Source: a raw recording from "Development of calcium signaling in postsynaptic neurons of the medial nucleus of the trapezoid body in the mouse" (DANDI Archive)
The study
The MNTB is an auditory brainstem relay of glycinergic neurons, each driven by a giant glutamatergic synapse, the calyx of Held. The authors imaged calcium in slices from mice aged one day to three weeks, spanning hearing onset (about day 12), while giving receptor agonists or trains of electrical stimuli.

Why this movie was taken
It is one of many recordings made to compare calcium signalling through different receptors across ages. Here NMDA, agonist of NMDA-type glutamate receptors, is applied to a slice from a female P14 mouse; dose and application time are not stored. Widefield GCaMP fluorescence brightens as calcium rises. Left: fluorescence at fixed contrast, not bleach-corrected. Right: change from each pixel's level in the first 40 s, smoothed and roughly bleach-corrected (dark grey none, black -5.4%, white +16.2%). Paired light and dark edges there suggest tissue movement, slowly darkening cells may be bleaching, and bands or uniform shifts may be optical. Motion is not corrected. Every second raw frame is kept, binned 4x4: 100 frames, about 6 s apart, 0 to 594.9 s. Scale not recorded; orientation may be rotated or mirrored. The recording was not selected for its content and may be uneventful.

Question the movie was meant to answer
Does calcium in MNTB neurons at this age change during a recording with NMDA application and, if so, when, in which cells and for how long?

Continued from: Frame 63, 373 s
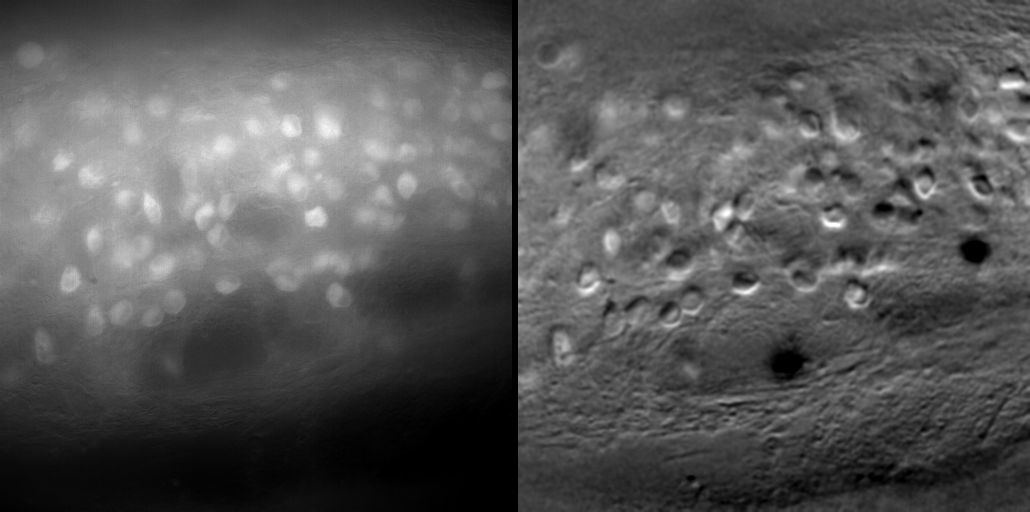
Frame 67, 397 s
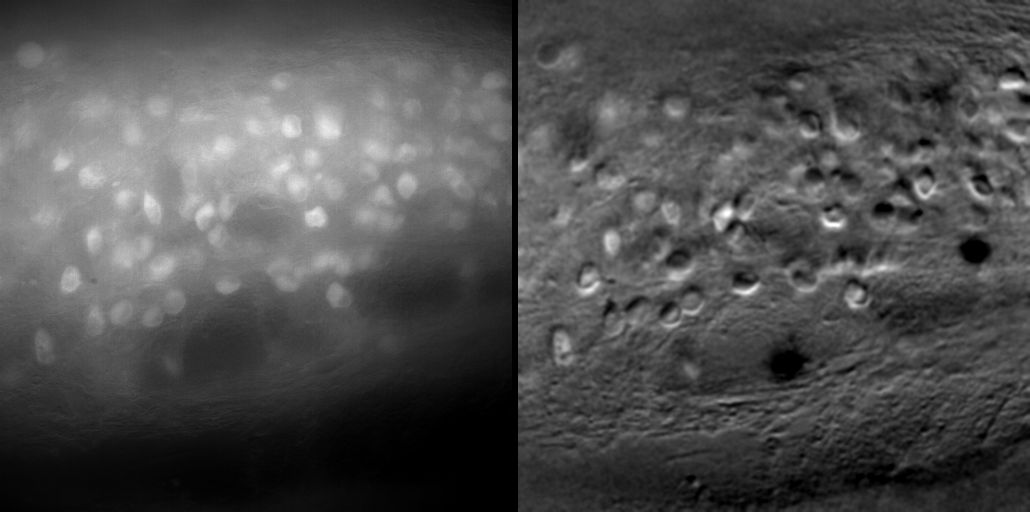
The principal neurons that kept their calcium raised still hold it at 397 s, while most of the others show no filled response. The oval soma on the far side of the nucleus and the brightest soma in the touching cluster are not flat: they gain a little more, to about 6% and 10% above baseline. Two outlined somata at opposite ends of the fibre-side border also remain about 5–6% up once movement is allowed for, so lasting elevation is less rare than filled shapes alone suggest.

In these cells slow entry probably still balances or exceeds extrusion, and weakened pumping or overloaded mitochondria would also fit. However, the two that gain are also becoming sharper, so a drift in focus could supply their extra brightness.

A small, soft-edged soma just above a pair of outlined cells lightens faintly from about 379–385 s. This could be a weak late rise, but it is too slight to call recruitment.

Both dark cells remain dark and neither widens. The margins lighten and then darken again by 397 s, including in nearly cell-free tissue, so that swing is optical. The slice creeps only slightly further over these 24 s.

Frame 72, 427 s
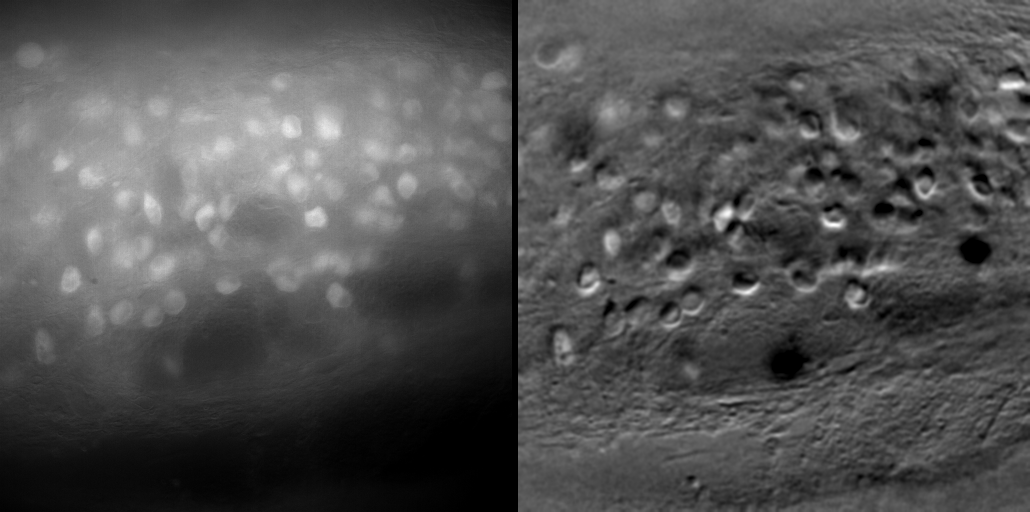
The principal neurons are close to a plateau: no soma newly fills and none of the persistent responders clearly recovers between 397 and 427 s. The bright soma in the touching cluster remains the largest lasting rise, about 10% above baseline even after allowing for displacement, so the dark edges beside it do not explain it. The oval soma on the far side of the nucleus holds near 6%. It has little dark edge, but it began as a blur and is now crisp, as the cluster soma is, so both have come into better focus and part of each rise is probably optical. Two somata on the fibre-side border keep about 5–6%.

This stability suits a slow balance between entry and extrusion, or a lasting loss of calcium control. A fixed focus change could also hold a signal steady, so the plateau alone does not prove that NMDA receptors are still open.

Both dark cells remain dark without widening, as expected after indicator loss. The abrupt lightening at 403 s and later darkening span cells and nearly cell-free tissue, so they are optical. The slice is creeping slowly, in the same direction as before.

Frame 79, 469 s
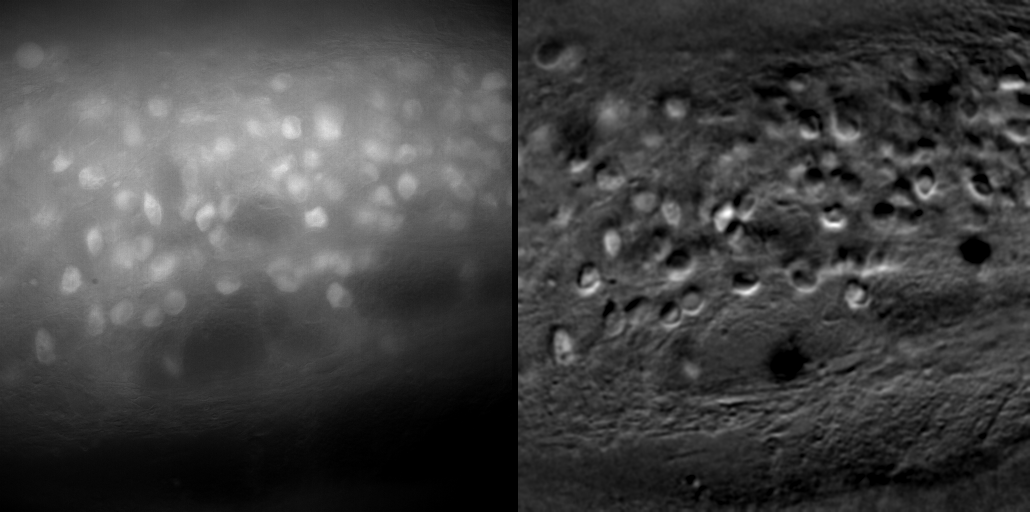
The principal neurons remain near a plateau, with no new soma filling and no persistent responder recovering between 427 and 469 s. The oval soma on the far side of the nucleus stays evenly filled. Of the two paler neighbours between it and the central cluster, one is clearly raised, by about 3–4%, while the other is within about 1% of baseline. Two soft-edged somata near the upper border are still gaining slowly, so not every cell is steady.

The steadiness of the others would fit a small NMDA-receptor current matched by extrusion; receptors containing GluN2C, common in mature MNTB, desensitise little [PMC6527682; PMC4929335]. It would also fit failing calcium clearance. In the upper, blurred cells slow refocusing is a strong alternative, since their outlines firm up as they brighten. Without a known washout, these cannot be separated.

The sharp darkening at 469 s affects cells, fibres and nearly cell-free margins together while filled somata keep their contrast, so it is optical rather than a synchronous calcium fall. Both dark cells are unchanged, and the slice moves little over this interval.

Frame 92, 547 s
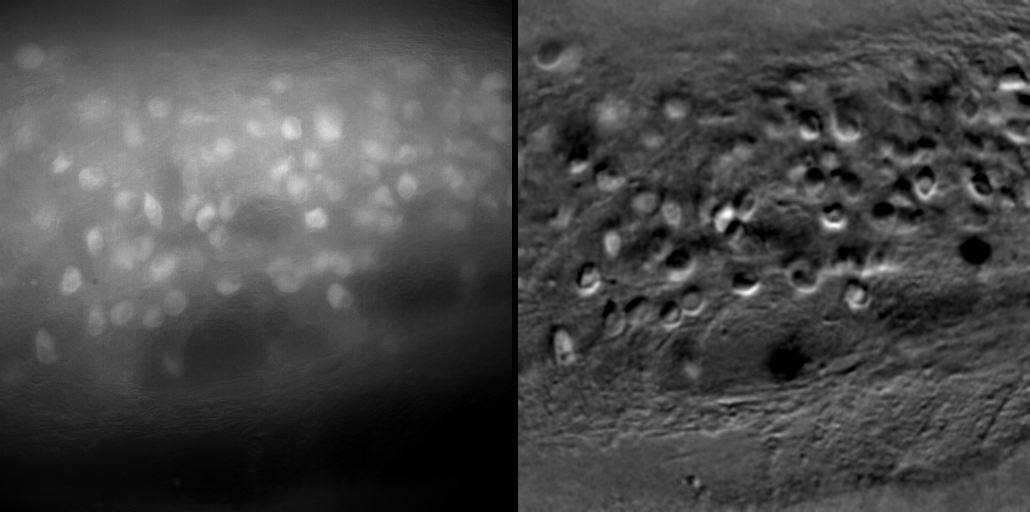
The principal neurons stay on their plateau to 547 s: no soma newly fills, and no persistent responder clearly recovers. The oval somata on the far side of the nucleus and the paler ones toward the central cluster keep almost the same fill, so any remaining calcium decay is too slow to resolve over these 78 s.

These lit cells still hold their GCaMP, unlike the two dark ones, so their membranes have probably stayed intact. A small maintained calcium influx or weakened extrusion remains plausible. However, a signal this constant is also what a fixed focus shift or imperfect bleach correction would leave, so the plateau is weaker evidence for ongoing NMDA-receptor entry than the staggered rises and falls after 156 s.

Both dark cells show no indicator recovery or further spread. The lightening by 481 s includes nearly cell-free margins and is optical, while steady outlines show the slice is almost still.

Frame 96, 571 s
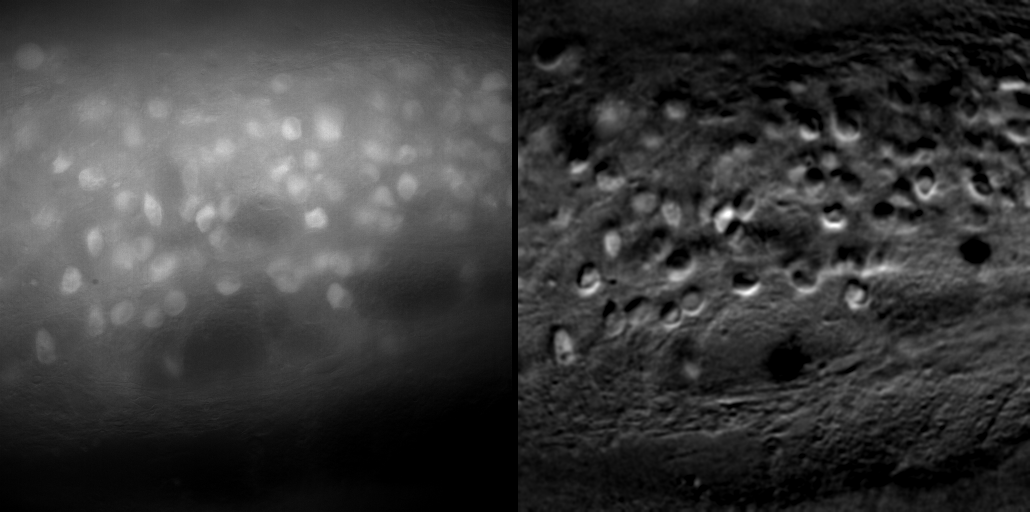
The principal neurons remain on their plateau through 571 s: no soma newly fills and no persistent responder recovers. The oval somata on the far side of the nucleus and the paler ones toward the central cluster keep their fill and contrast to the last frame. Any continuing NMDA-receptor entry is therefore matched by extrusion, or calcium clearance has failed. A fixed focus offset remains an alternative that another flat 24 s cannot exclude.

The sharp darkening at 571 s is optical: it is strongest in the nearly cell-free margins and fibres, and arrives within one 6 s step after four almost identical frames. Neurons lowering their calcium together would dim mainly at their somata.

Both dark cells stay dark at the same size, as expected of cells that have lost their indicator for good. A blurred dark patch within the band, near the far side, also holds its place through the illumination change, so it probably belongs to the tissue, perhaps a deeper cell that lost indicator or shifted.

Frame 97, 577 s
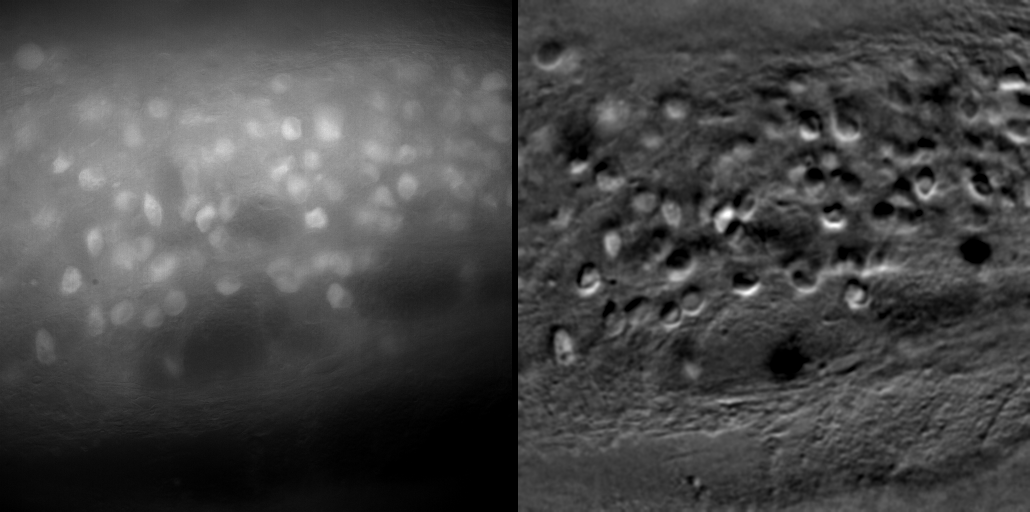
The principal neurons do not visibly change their calcium over these 6 s: no soma newly fills, and the persistent responders keep their shape and contrast. The lightening is greatest in the nearly cell-free margins and fibres and undoes the darkening at 571 s within one frame. This supports an optical cause for that darkening, since neurons lowering and restoring calcium together would change mainly at their somata.

Among the lit cells, the smaller oval soma on the far side of the nucleus has almost no dark edge, so displacement adds little to its fill. It was an early responder whose rise eased and then returned as its outline sharpened, so its present level is probably part calcium and part focus. The larger, more peripheral oval has a dark rim along one side, so displacement probably adds to its apparent rise. Maintained entry, weak extrusion and a focus offset remain unseparated.

Both dark cells stay dark at the same size through the illumination swing, consistent with permanent indicator loss.

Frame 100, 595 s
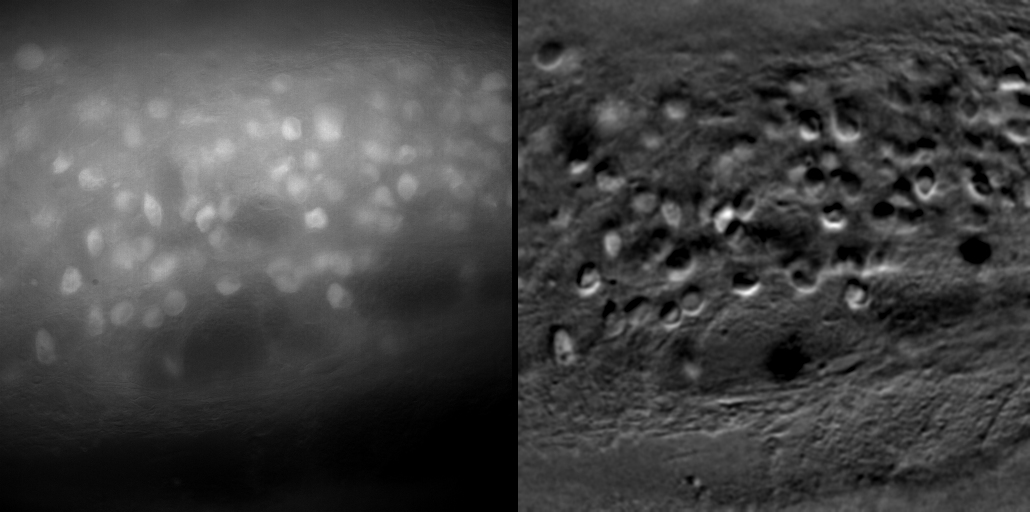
The principal neurons end the recording on their plateau: between 577 and 595 s no soma newly fills and none recovers. The smaller oval soma on the far side of the nucleus keeps its even fill, so any calcium clearance there is too slow to see. Maintained entry, weak extrusion and a focus offset remain unseparated.

For the movie's question, calcium did rise, and not only in a few cells: about half of the distinguishable somata (34 of 73) gained more than 2%, typically about 4%, while the glow between them rose by about 6%. The rise began at about 156–168 s, recruited cells one by one until roughly 280 s, and lasted from about 20 s to several minutes. This suggests that NMDA-driven entry survives in many neurons at P14 but is uneven between neighbours, perhaps through differences in receptor number, depth or depolarisation. The application time is not stored, but three other NMDA recordings from P14 mice, one of them this animal, also start rising near 156–170 s, and a slice from this animal given DHPG shows no such rise, so the link to NMDA is strong, though indirect.

Both dark cells end without regaining indicator, so their loss looks permanent; whether NMDA caused it is unproven.

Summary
MNTB principal neurons normally fire when a calyx of Held releases glutamate. Their NMDA receptors can admit calcium, but need a co-agonist and relief of magnesium block; pumps and exchangers then clear it. The neurons stayed near baseline until about 150 s. From 156–168 s about half a dozen scattered somata raised calcium, with whole cell bodies filling. Others joined one at a time until roughly 280 s, while early responders were already recovering; in all about half of the distinguishable somata (34 of 73) rose by more than 2%, typically about 4%. The glow between somata rose by about 6% within the nucleus but hardly in the margins, so out-of-focus cells and processes probably took part. One soma rose and fell within about 30 s, then rose again from about 260 to 360 s. This patchwork suggests that local drug arrival, receptor number, depolarisation and clearance differed between cells. Most responders had lost at least half of their rise by about 380 s, and a minority stayed bright to 595 s. Two cells went dark, from about 174 and 228 s, and never recovered, probably through membrane failure and indicator loss. The slice began a steady slide at about 162 s, eventually about a quarter of a soma diameter, and its focus changed, perhaps partly by swelling. Abrupt brightness swings that were strongest in nearly cell-free margins were optical.

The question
The movie answers this largely. Calcium did rise, in about half of the visible principal neurons. The 156–168 s frames show the onset best, because somata fill without paired edges; the 174–282 s frames show staggered recruitment, and those from 186 to 380 s show recovery. Responses lasted from about 20 s to several minutes. The somata still bright at 397–595 s make the longest durations uncertain: their rise survives correction for sideways movement, but several came into sharper focus as they brightened. The application time is missing and no antagonist was tested. Even so, three other NMDA recordings from P14 mice begin rising near 156–170 s, and a slice from the same animal given DHPG shows no soma rising then, so NMDA is the likely cause. Non-responding neurons might lack functional receptors, remain magnesium-blocked, or have received too little drug.

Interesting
1. Two cells lost fluorescence permanently without a visible preceding rise, both after responses began, the first over about a minute. This could be excitotoxic membrane failure or spontaneous death of slice-damaged cells. A similar dark spot appears in another P14 slice given NMDA. I am fairly confident of indicator loss, but unsure of cause. Propidium iodide entry, with and without an NMDA antagonist such as APV, would test it.

2. Close neighbours differed in onset and duration, and one cell responded twice: the soma beside the teardrop-shaped cell recovered within about 30 s and filled again a minute later, while one of the touching pair stayed lit and its partner recovered. Their receptors, depolarisation or calcium extrusion may differ. I am fairly confident of the differences, less of their source. Local NMDA puffs during patch recordings, in low magnesium and with calcium-channel blockers, could separate these.

3. One border soma with a dim centre at 0 s looks more evenly filled by 427–595 s; the teardrop cell does not change in this way. GCaMP can enter the nucleus of calcium-loaded, injured neurons [PMC11232372], but the focus clearly changed here too. My confidence is low. Confocal stacks with a nuclear marker, before and after NMDA, would decide.

